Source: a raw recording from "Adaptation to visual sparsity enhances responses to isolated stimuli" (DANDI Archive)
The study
The authors image genetically targeted neurons of the motion-vision pathways in the optic lobe of living, head-fixed Drosophila by two-photon microscopy while the fly views light and dark patterns. They ask how these neurons adapt to stimulus sparsity, that is, whether contrast changes are rare and isolated or dense.

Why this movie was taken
It is one recording of many, covering several cell types and flies, and was not chosen for what it shows. L3 lamina neurons, postsynaptic to photoreceptors, express the calcium sensor GCaMP6f (brighter = more calcium) in a female 2-7 days old. One optical plane is shown. Top: fluorescence. Bottom: change from each pixel's median in the clip (grey none, white brighter, black dimmer). This is the first minute (0 to 59.69 s) of 15 min. Four raw frames are averaged per frame, about 0.31 s at the stated 13 frames/s; the file also carries a conflicting rate of 3. Fast changes are therefore blurred. Stimuli, their times and the spatial scale are not recorded. Background was subtracted and the image smoothed; bleaching was not corrected, and some tissue motion may remain. Speckle is photon noise; faint stripes may be stray stimulus light.

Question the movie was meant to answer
Does calcium in L3 neurons change during the visual stimulation session, and if so when, where and in which direction?

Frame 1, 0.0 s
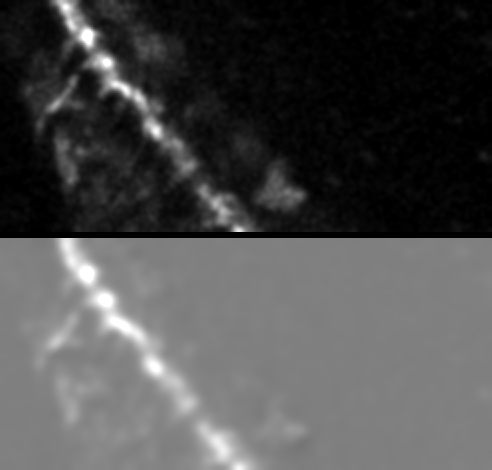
L3 neurons are lamina cells, one per column of the eye, that receive histamine from photoreceptors R1-R6. Histamine opens chloride channels, so in earlier work light hyperpolarizes L3 and darkness depolarizes it, raising calcium in its terminals in medulla layer M3. L3 signals in a graded way, without needing spikes, and carries a relatively sustained luminance signal that helps downstream motion pathways correct contrast. The session asks how calcium in these cells follows light and dark patterns, and whether that depends on how sparse the changes are.

The beaded band is probably a row of L3 terminals from neighbouring columns, cut edge-on in M3. The thin side process may be an L3 axon, and the fainter patches are L3 neurites or cell bodies, or out-of-focus tissue.

The terminals begin this minute with high calcium relative to what follows: the whole row lies well above its own clip median, the side process less so, while the empty background stays neutral. A shared rise across columns would fit a dark or dimming field before or at the start, but the stimulus is unknown. Uncorrected bleaching, or a response to the laser switching on, could also make the first frame the brightest, so later frames must show whether the signal drops and recovers.

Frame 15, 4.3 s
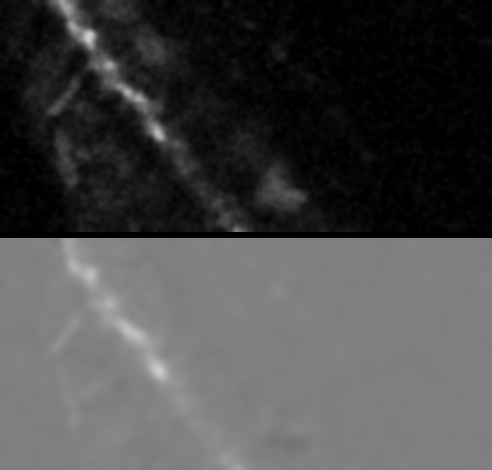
Calcium in the L3 terminals falls, mostly in one late step rather than as a steady decline. The row stays high for about the first 1.5 s, eases to a shallow dip at 2.8 s, partly rebounds at 3.1 to 3.7 s, then dims along its whole length within about 0.6 s. Terminals in the middle of the row keep more signal than those at the end near the isolated bright patch, and most remain above their clip median. The side process dims too, so it probably belongs to the same cells.

A brightening field could do this: histamine would hyperpolarize L3, voltage-gated calcium channels would close, and extrusion would clear the calcium while GCaMP6f unbinds it. The uneven loss may mean columns saw different luminance, but no stimulus record tests this.

The two phases probably differ in cause. The bright patch beside the row loses about a quarter of its signal between 0.6 and 3.4 s, so bleaching, a response to laser onset or a small focus change may contribute to the slow early decline. During the late step the patch holds steady, which argues against a global loss of excitation and for a real fall in L3 calcium.

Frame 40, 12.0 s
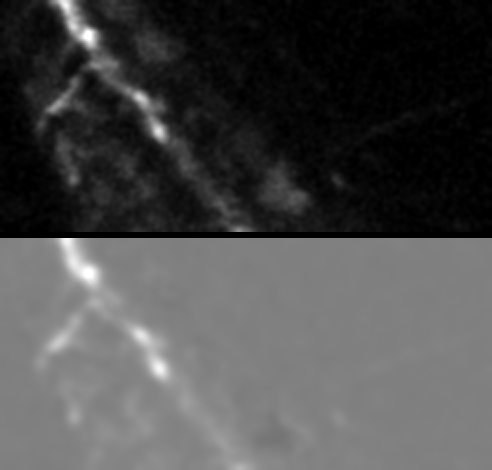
Calcium in the L3 terminals now rises and falls at a regular interval of about 2 s, so the earlier drop was reversible and bleaching cannot explain it. The row bottoms out at 4.6, 6.8, 8.6 and 10.8 s and peaks near 5.2, 7.1, 9.2 and 11.4 s, with all columns moving almost together.

A field alternating between dark and light over the whole row could do this: dimming reduces histamine release, L3 depolarizes and calcium enters, and brightening reverses it. The side process rises and falls with the terminals, so L3 probably shares the signal between its branches.

The row end near the isolated patch responds on every cycle, but its peaks shrink gradually, while the side-process end repeats at nearly full height. Adaptation in those columns, bleaching or slow loss from the focal plane could cause that decline.

The patch changes by only a few per cent, which argues against global excitation changes. A faint distant process appears with each high phase from 4.9 s, although it was missing in the first 4 s when the terminals were brighter, so the focal plane probably moved slightly around then.

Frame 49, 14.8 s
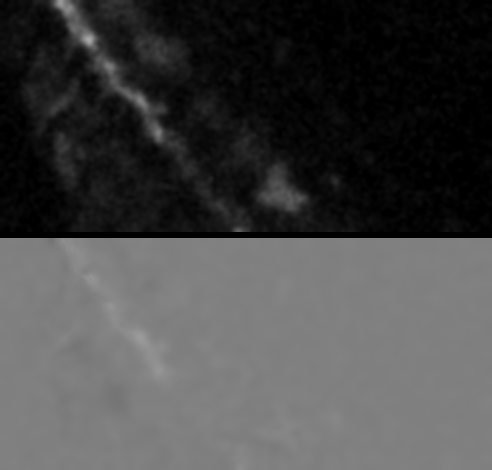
Calcium in the L3 terminals completes another cycle of the 2 s rhythm. It falls from 12.0 s to a trough at 12.9 s, is high again by 13.2 s, holds to 13.8 s, then drops close to the clip median by 14.8 s. The rise takes at most about 0.6 s and the fall about 1 s, fitting quick calcium entry on depolarization followed by slower extrusion and unbinding from GCaMP6f, although the frame averaging blurs the true kinetics.

Columns empty to different depths rather than at clearly different times. At the 12.9 s trough the side-process end is back at its clip median while the mid-row beads keep more than a third of their peak excess, yet all columns turn within about 0.1 s of one another. This favours a drive shared by the whole row, with some terminals clearing calcium less fully before the next rise.

The side process again follows the terminals, and the faint distant process returns with the high phase, so it may be an L3 neurite. The isolated patch stays nearly steady, though its outline still shifts, so small focus changes may contribute.

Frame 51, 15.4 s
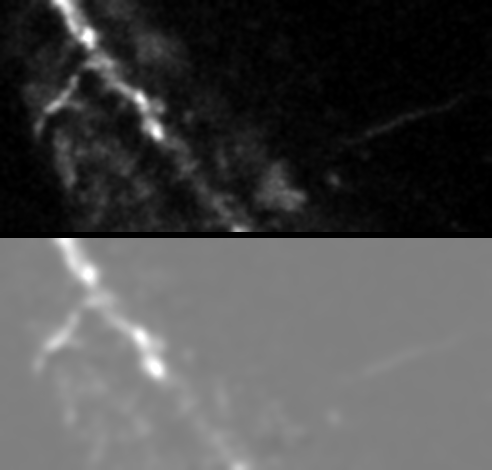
Calcium in the L3 terminals climbs again, on schedule with the 2 s rhythm: the row rises from near its clip median at 14.8 s to an intermediate level at 15.1 s and a strong peak at 15.4 s. A dimming field could do this by relieving histamine inhibition, so that L3 depolarizes and calcium enters, but the stimulus remains unknown.

The mid-row bead is slightly ahead at 15.1 s, and the terminals on the side-process end catch up by 15.4 s; the lead is less than about 0.1 s, too short to be a travelling stimulus like an edge crossing the row slowly. The row toward the isolated patch gains much less brightness, but in proportion to its own level it roughly doubles, as does the side-process end. Its cells therefore respond too, and probably carry less GCaMP6f or lie partly out of the plane.

The side process and faint distant process rise in step with the row, which supports shared L3 activity. Both also sharpen and new beads stand out beside the row, so tissue moving through the focal plane may add something. The isolated patch, however, does not lose brightness, so a shared focus change is not the main cause.

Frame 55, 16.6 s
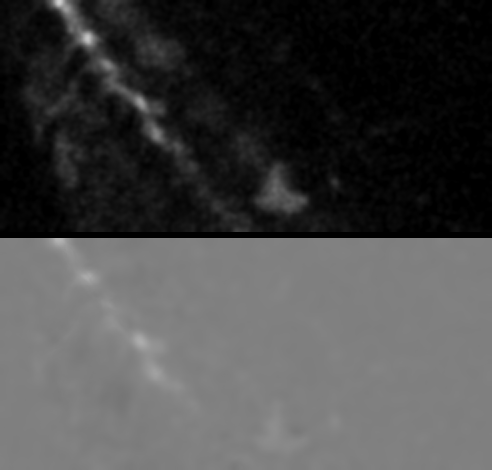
Calcium in the L3 terminals falls again, ending a high phase that held from 15.4 to 15.7 s. The row weakens slightly by 16.0 s and steadily after that, and by 16.6 s only the main beads stay modestly above their clip median. This decline of about 0.9 s resembles the previous one and is slower than the rise. A brightening field could hyperpolarize L3 and stop calcium entry, leaving extrusion and GCaMP6f unbinding to shape the decay.

The cells have now risen and fallen about every 2 s since 4.6 s, too regularly for spontaneous activity or restless tissue to be likely. A periodic light-dark stimulus is the best explanation, although none is recorded.

The side process dims while largely keeping its outline through 16.3 s, which favours a real calcium fall, and the distant process has nearly vanished by 16.6 s. The isolated patch instead becomes slightly brighter and more compact, so it probably does not share the L3 signal; a small focus shift could still contribute.

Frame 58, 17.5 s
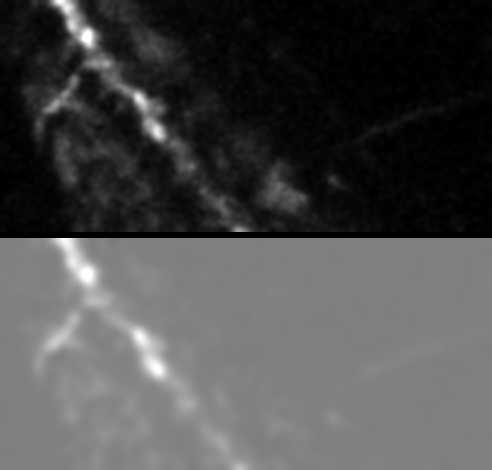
Calcium in the L3 terminals drops to its lowest point of this cycle, then surges along the whole row. At 16.9 s only mid-row beads and a spot at the cut-off end clearly exceed their clip median; by 17.2 s the row is strongly raised, and by 17.5 s it is higher still. Dimming could trigger this by lowering histamine, so that L3 depolarizes and calcium enters.

Troughs have now come about 2 s apart since 4.6 s. Another L3 fly also cycles every 2 s over the first 17 s of its own recording, rising about 0.3 s later than this one. Two brains would not keep such time by chance, so a shared visual stimulus very probably drives the cells.

The row end near the isolated patch joins at about the strength of the last two peaks, still well below its first responses, so slow adaptation, bleaching or drift out of focus there remains possible.

The side and distant processes rise with the row, as does the diffuse tissue beside it, perhaps fine or out-of-focus neurites. The beads keep their positions and the isolated patch loses no brightness, which favours real calcium entry over tissue motion.

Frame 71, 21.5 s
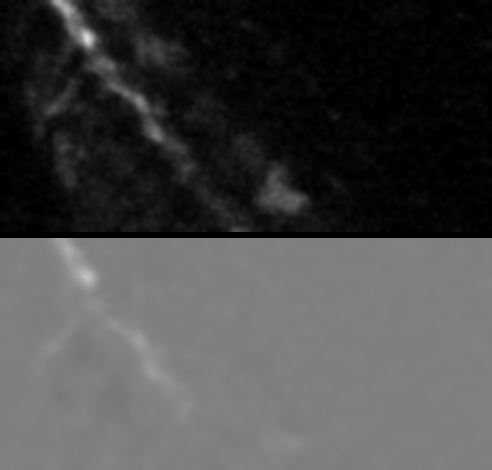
Calcium in the L3 terminals stays high far longer than in earlier cycles, then falls. The row is raised without a full trough from 17.2 to 21.2 s, about 4 s. The mid-row beads ease by 19.4 to 19.7 s and partly regain by 20.9 s, while the side-process end holds strongest. By 21.5 s the whole row has dimmed, though not to its deepest trough. The regular 2 s cycling has therefore stopped, probably because the stimulus changed rather than because the cells lost the rhythm.

Prolonged darkness could keep histamine low and L3 depolarized; a maintained plateau with partial decay suits the sustained responses L3 gives to dark steps in earlier work (PMC8967382). Brightening could then end calcium entry.

The side process falls with the terminals, but the distant process is already nearly gone at 20.9 s while the row is still bright, so their link is looser than I suggested. The isolated patch scarcely changes as the row falls, so a focus shift is unlikely to cause the drop.

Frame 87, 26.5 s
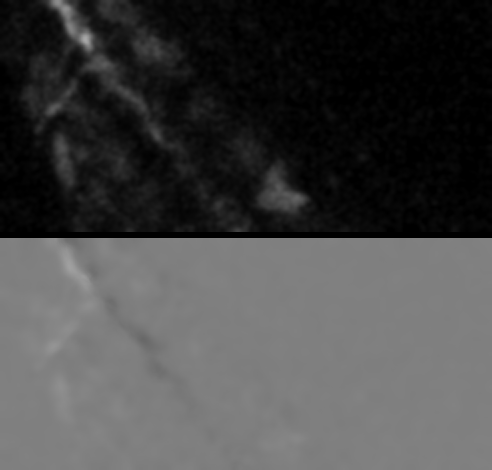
Calcium in the L3 terminals finishes falling and then stays low for several seconds. The row drops from its partly raised state at 21.5 s to its clip median or slightly below by 22.5 s and stays low to 25.8 s. Steady brightness would do this: continued histamine release would hold L3 hyperpolarized and its calcium channels closed. A uniform grey or blank interval is also possible.

By 26.5 s the columns diverge: the side-process end has climbed from well below its clip median to about level with it since 25.8 s, while the mid-row and far terminals remain low. Local dimming over the first columns could explain this. The raised end has a bright flank beside a dark one, which suggests a slight shift as well, but the rise builds over two frames, so calcium entry is probably beginning there.

The side process and an elongated neurite-like patch beyond it sharpen at 24.9 s without a clear gain in signal, as a focus change would do. At 26.5 s both brighten together with the side-process end, so they may belong to those columns rather than to the whole row. The isolated patch stays nearly steady.

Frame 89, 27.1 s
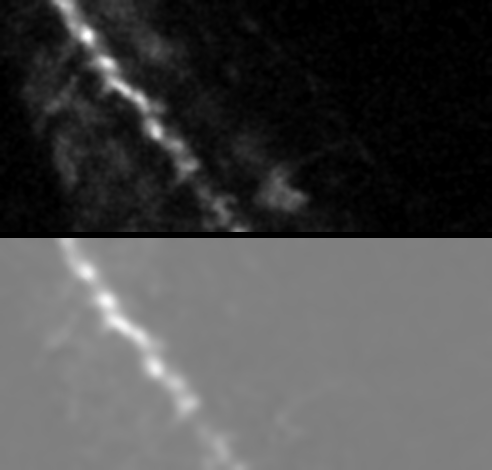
Calcium in the L3 terminals surges after the quiet seconds, and the rise passes along the row from column to column. The side-process end peaks first, at 26.8 s, when mid-row beads are only partly raised and the end near the isolated patch is still at its clip median. By 27.1 s the mid-row is strongly raised and the far end has joined, while the first terminals have already eased.

Neighbouring L3 terminals sample neighbouring points in space, so a dark edge sweeping across the eye could relieve histamine inhibition in this order. Patchy darkening could too.

The side process, elongated patch and nearby diffuse tissue rise and fall with the side-process end, so they probably belong to those columns. The side process leads the mid-row here, which a shared brightness change could not produce.

The isolated patch keeps its brightness and compactness while the faint distant process reappears, so a tilt or focus shift may alter amplitudes slightly but is unlikely to create the sequence.

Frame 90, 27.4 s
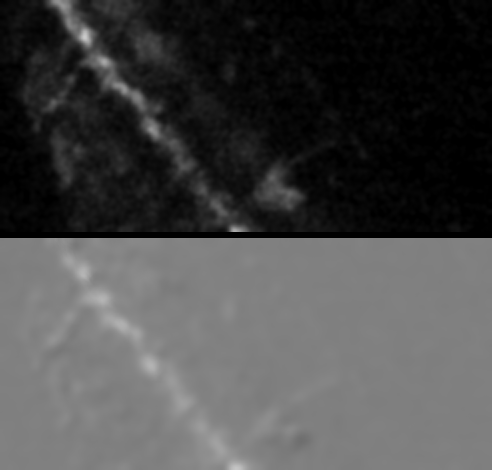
Calcium in the L3 terminals falls sharply across most of the row, while the end near the isolated patch holds and its cut-off bead rises further. The mid-row loses more than half of its excess over the clip median within one 0.3 s step, though it stays above it. With the earlier peaks, this makes the maximum pass from the side-process end through the mid-row to the cut-off end within about 0.4 to 0.6 s, as expected if a dark feature swept across neighbouring columns and brightening followed behind it.

This drop is faster than the earlier declines, in which the mid-row kept about two thirds of its signal per frame instead of half. A brief dark feature probably lets in calcium for a shorter time than a long dark phase, so less of it lingers; a small movement of the row and isolated patch between these frames may add to the loss.

The side process keeps falling after its early peak, as the side-process-end columns do, which supports their link. It looks sharper mainly because the surrounding haze fades.

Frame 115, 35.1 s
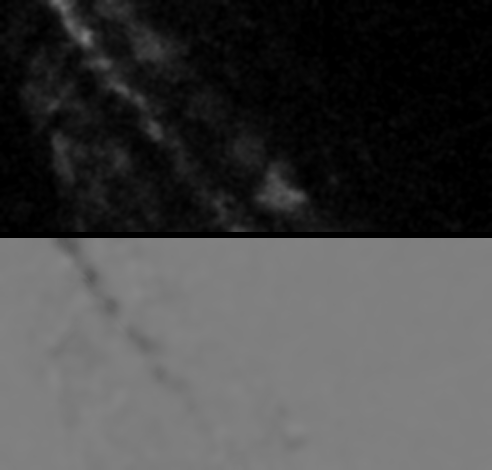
Calcium in the L3 terminals finishes falling and then stays low for more than 6 s, the longest quiet phase so far. By 28.6 s the side-process end is already below its clip median while the mid-row is near it; the mid-row sinks below by 29.8 s. The row is low at every later sampled moment, with only small fluctuations, although a brief peak between samples could be missed.

Steady light could do this: continuing histamine release would keep L3 hyperpolarized and its calcium channels mostly closed. The lack of recovery suits L3's known sustained luminance signal, but a blank or grey interval between stimuli would look similar.

The side-process end lies furthest below its median and the far end close to it, probably because the far columns were less active in this clip and so have less excess to lose.

The isolated patch stays bright and compact, arguing against bleaching or lost excitation. The distant process has vanished and the side process is faint, so a focus change may contribute.

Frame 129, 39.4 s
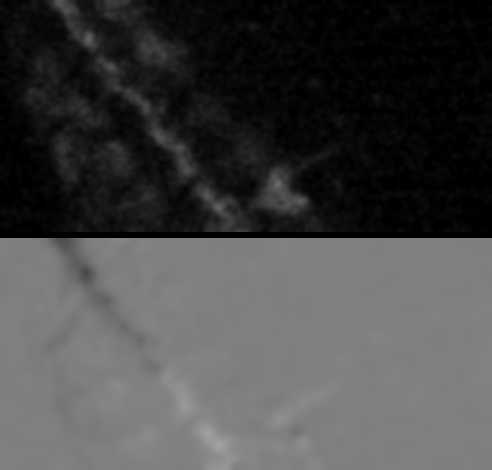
Calcium in the L3 terminals stays low to 38.8 s, extending the quiet phase to about 9 s, and then rises in only part of the row. By 39.4 s the terminals nearest the isolated patch are well above their clip median, the adjoining mid-row terminals are modestly raised, and the side-process end remains below its median.

Darkening over only the far columns' part of the visual field could do this, releasing them from histamine inhibition while their neighbours stay hyperpolarized. At 27 s the side-process end led; if the rise now spreads the other way, a dark edge travelling in the opposite direction becomes plausible, but one frame cannot show direction.

The far terminals about double their signal, reaching much the same level as at their peaks between 13 and 17 s. They respond reliably, and their low absolute brightness probably still reflects less GCaMP6f or a poor position in the plane.

The distant process reappears with the far end and may belong to those columns. The isolated patch also changes outline, so a local tilt or focus shift could contribute.

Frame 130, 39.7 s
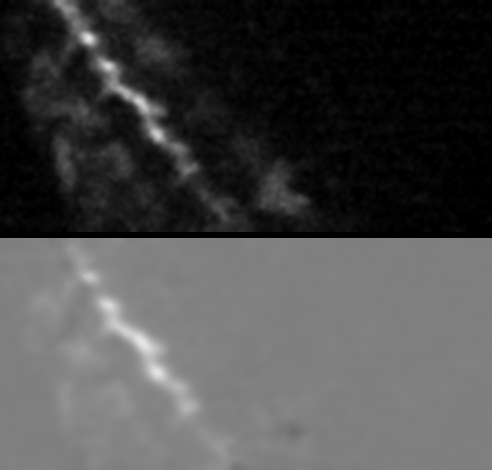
Calcium in the L3 terminals now surges through the mid-row while the terminals nearest the isolated patch, which led at 39.4 s, begin to fall, with the cut-off bead already back below its clip median. Within one 0.3 s step the mid-row goes from at or below its median to its strongest excess of this response, and the side-process end has risen only modestly. The activity therefore moves from the far end toward the side-process end, opposite to the order at 27 s.

This strengthens the idea of a dark edge or bar crossing the columns in the reverse direction, with each L3 depolarizing as its histamine input drops and recovering as light returns. Columns darkened separately in that order would look similar.

The distant process vanishes as the far end falls, consistent with belonging to those columns. The side process rises only modestly, as does the side-process end, so the two may still be linked. The isolated patch dims slightly and loosens, so movement may alter the amplitudes.

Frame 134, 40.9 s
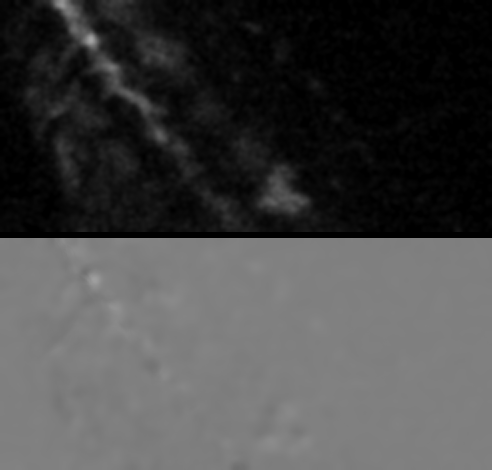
Calcium in the L3 terminals completes its passage along the row and then decays. The side-process end surges to its peak at 40.0 s while the mid-row is already falling, so the maximum moved from the far end through the mid-row to the side-process end in about 0.6 s. This is the reverse of the sequence at 27 s and takes about as long, as expected if a dark bar or edge crossed these columns the other way, although the stimulus remains unknown. Another L3 fly shows a passage in the same order at almost the same moment of its own recording, so a shared stimulus is far more likely than tissue motion.

The side-process end then loses its excess progressively over about 0.9 s, almost reaching its clip median by 40.9 s. Returning light could stop calcium entry, leaving extrusion and GCaMP6f unbinding to set this slower tail.

The side process appears with that end's peak and fades alongside it, so it probably belongs to those columns. Small paired light and dark flanks at 40.9 s suggest only slight movement.

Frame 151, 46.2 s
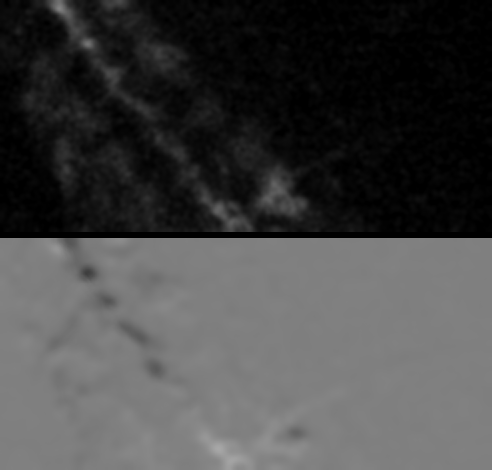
Calcium in the L3 terminals sinks back to a low state, and then only the far end rises. The row drops just below its clip median by 41.8 s, is clearly below it at 42.8 s and stays there to 45.2 s, as expected if steady light kept L3 hyperpolarized, although brief peaks between samples could be missed. By 46.2 s the terminals nearest the isolated patch are well above their median while the mid-row and most of the side-process end remain below.

This repeats the pattern at 39.4 s, so another dark edge or bar may be entering the same far columns. If so, the mid-row should rise next; local darkening alone would leave it low.

The row and isolated patch have paired light and dark flanks, showing a small shift, but the far end brightens without a matching dark flank, so calcium probably did rise. The distant process is faintly visible at 43.7 s while the far end is low, which weakens my suggestion that it belongs to those columns.

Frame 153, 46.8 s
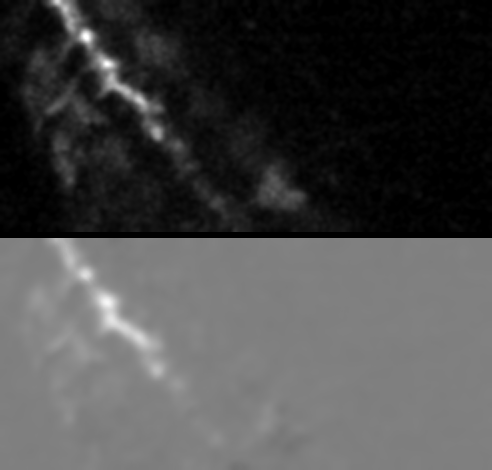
Calcium in the L3 terminals again moves from the far end toward the side-process end, as predicted at 46.2 s if a dark edge or bar were crossing the columns. At 46.5 s the mid-row is strongly raised while the far end has lost some of its excess and the side-process end is still below its clip median. By 46.8 s the mid-row terminals closer to the side process are brightest, that end has risen well above its median, and the far end is almost back to its own. Local darkening confined to the far columns is now unlikely, and this repeat of the order at 39 to 40 s, about 7 s later, makes a repeated stimulus plausible.

Diffuse tissue beside the row brightens with the mid-row and partly fades as the activity moves on, so it may be out-of-focus neurites of those columns. The side process sharpens with its own end, supporting their link. The row shifts slightly, but motion alone would not readily produce this ordered sequence.

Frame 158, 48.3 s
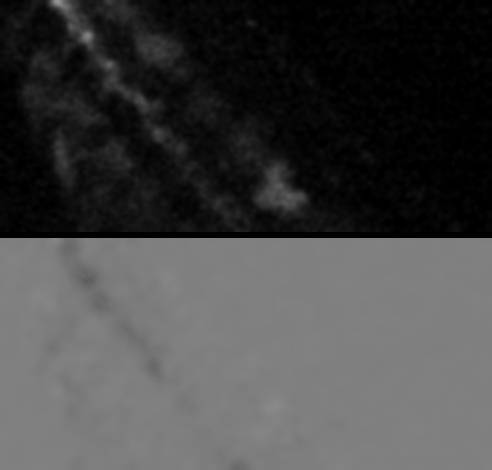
Calcium in the L3 terminals finishes its passage along the row and returns to the low state. At 47.1 s the side-process end reaches its peak while the mid-row has already lost much of its excess, so the maximum took about 0.9 s from the far end, the same order as at 39 to 40 s. This fits a dark bar or edge crossing the columns, with light returning behind it.

The side-process end then loses most of its excess within 0.3 s and declines more slowly. The mid-row is below its clip median by 47.7 s and the last terminals by 48.3 s. Returning histamine inhibition would stop calcium entry, leaving extrusion and GCaMP6f unbinding to set the tail. Being below median probably means a return to the low baseline, not an undershoot.

The side process has already dimmed at 47.1 s as its end peaks, weakening the link I drew at 46.8 s; it may follow mid-row columns or focus. The isolated patch stays bright and becomes more compact, so a small focus shift may contribute.

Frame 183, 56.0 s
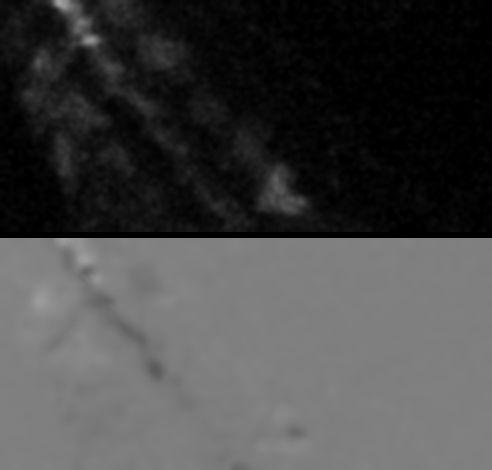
Most L3 terminals hold low calcium through this interval, with one weak response near 52.5 s and another beginning at 56.0 s. The row is below its clip median at 49.5 and 50.8 s, as steady light and continued histamine would produce. Between 51.7 and 52.3 s the columns from the side-process end through the mid-row all rise by roughly a third to a half over their low level, just reaching their clip median in places, while the far end barely changes. They decline over the next 1.5 s without any clear order along the row. This is much smaller than the earlier sweeps, and a mild or partial dimming over those columns could do it; a slow focus change cannot be ruled out.

At 56.0 s the side-process end brightens while the mid-row and far end stay low. The bright and dark flanks, blurred mid-row and brighter neighbouring tissue suggest movement as well. A similar pattern at 26.5 s preceded a real sweep, so a mid-row rise next would support calcium entry.

The distant process appears clearly at 50.8 s while the terminals are low and has faded by 52.3 s, so its brightness is a poor guide to L3 activity here.

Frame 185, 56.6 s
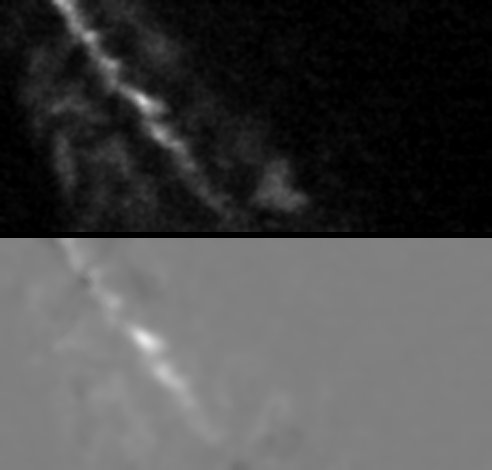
Calcium in the L3 terminals surges in column order, starting at the side-process end, so the brightening at 56.0 s probably included the start of a real response as well as movement. That end peaks at 56.3 s while the mid-row is only partly raised and the far end is still near its clip median. By 56.6 s the mid-row carries the largest excess, the far end has begun a modest rise, and the first terminals have lost much of theirs.

This is the order seen at 27 s and the reverse of that at 39 and 46 s. A dark edge or bar crossing the columns could relieve histamine inhibition in this sequence, with light returning behind it. The same columns can therefore be recruited from either end, which favours moving input over a fixed difference in their response speed.

The side process and elongated patch brighten and fade with the first terminals, again suggesting they share columns. Part of the diffuse tissue goes on brightening as the mid-row peaks, so it probably mixes neurites of several columns. The isolated patch loosens without losing brightness, so a focus shift may alter the amplitudes.

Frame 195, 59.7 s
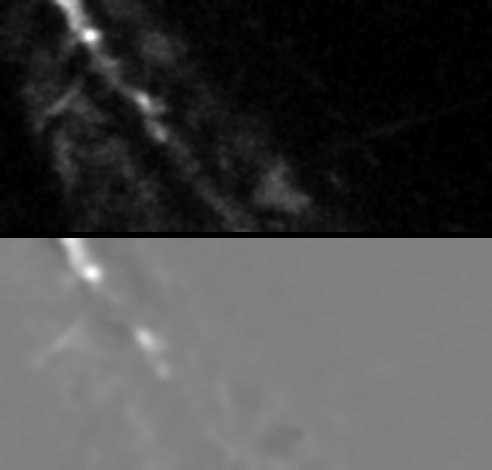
Calcium in the L3 terminals ends its sweep, then rises along the whole row at once and holds. The far end peaks at 56.9 s, completing a passage of about 0.6 s, and by 57.2 s most of the row is near its clip median. By 57.8 s every part of the row is raised again, most at the side-process end and two mid-row beads, with no order between columns. The plateau persists to 59.7 s; the side-process end keeps most of its excess, while the mid-row beads lose about half.

The bright and dull beads are much the same as during the 17 to 21 s plateau, so their contrast probably reflects GCaMP6f content and depth more than separate dark areas. A broad dark field could depolarize the whole row by limiting histamine, and the plateau suits L3's sustained responses to darkness (PMC8967382). The rise relative to each column's low level is nevertheless about twice as large at the side-process end as at the far end, so the drive may be uneven.

Paired flanks at 57.5 s show a shift, but later the active beads stay put, favouring real calcium entry. The side process sharpens, then fades somewhat, so focus may contribute. This strong late response argues against serious bleaching within the minute.

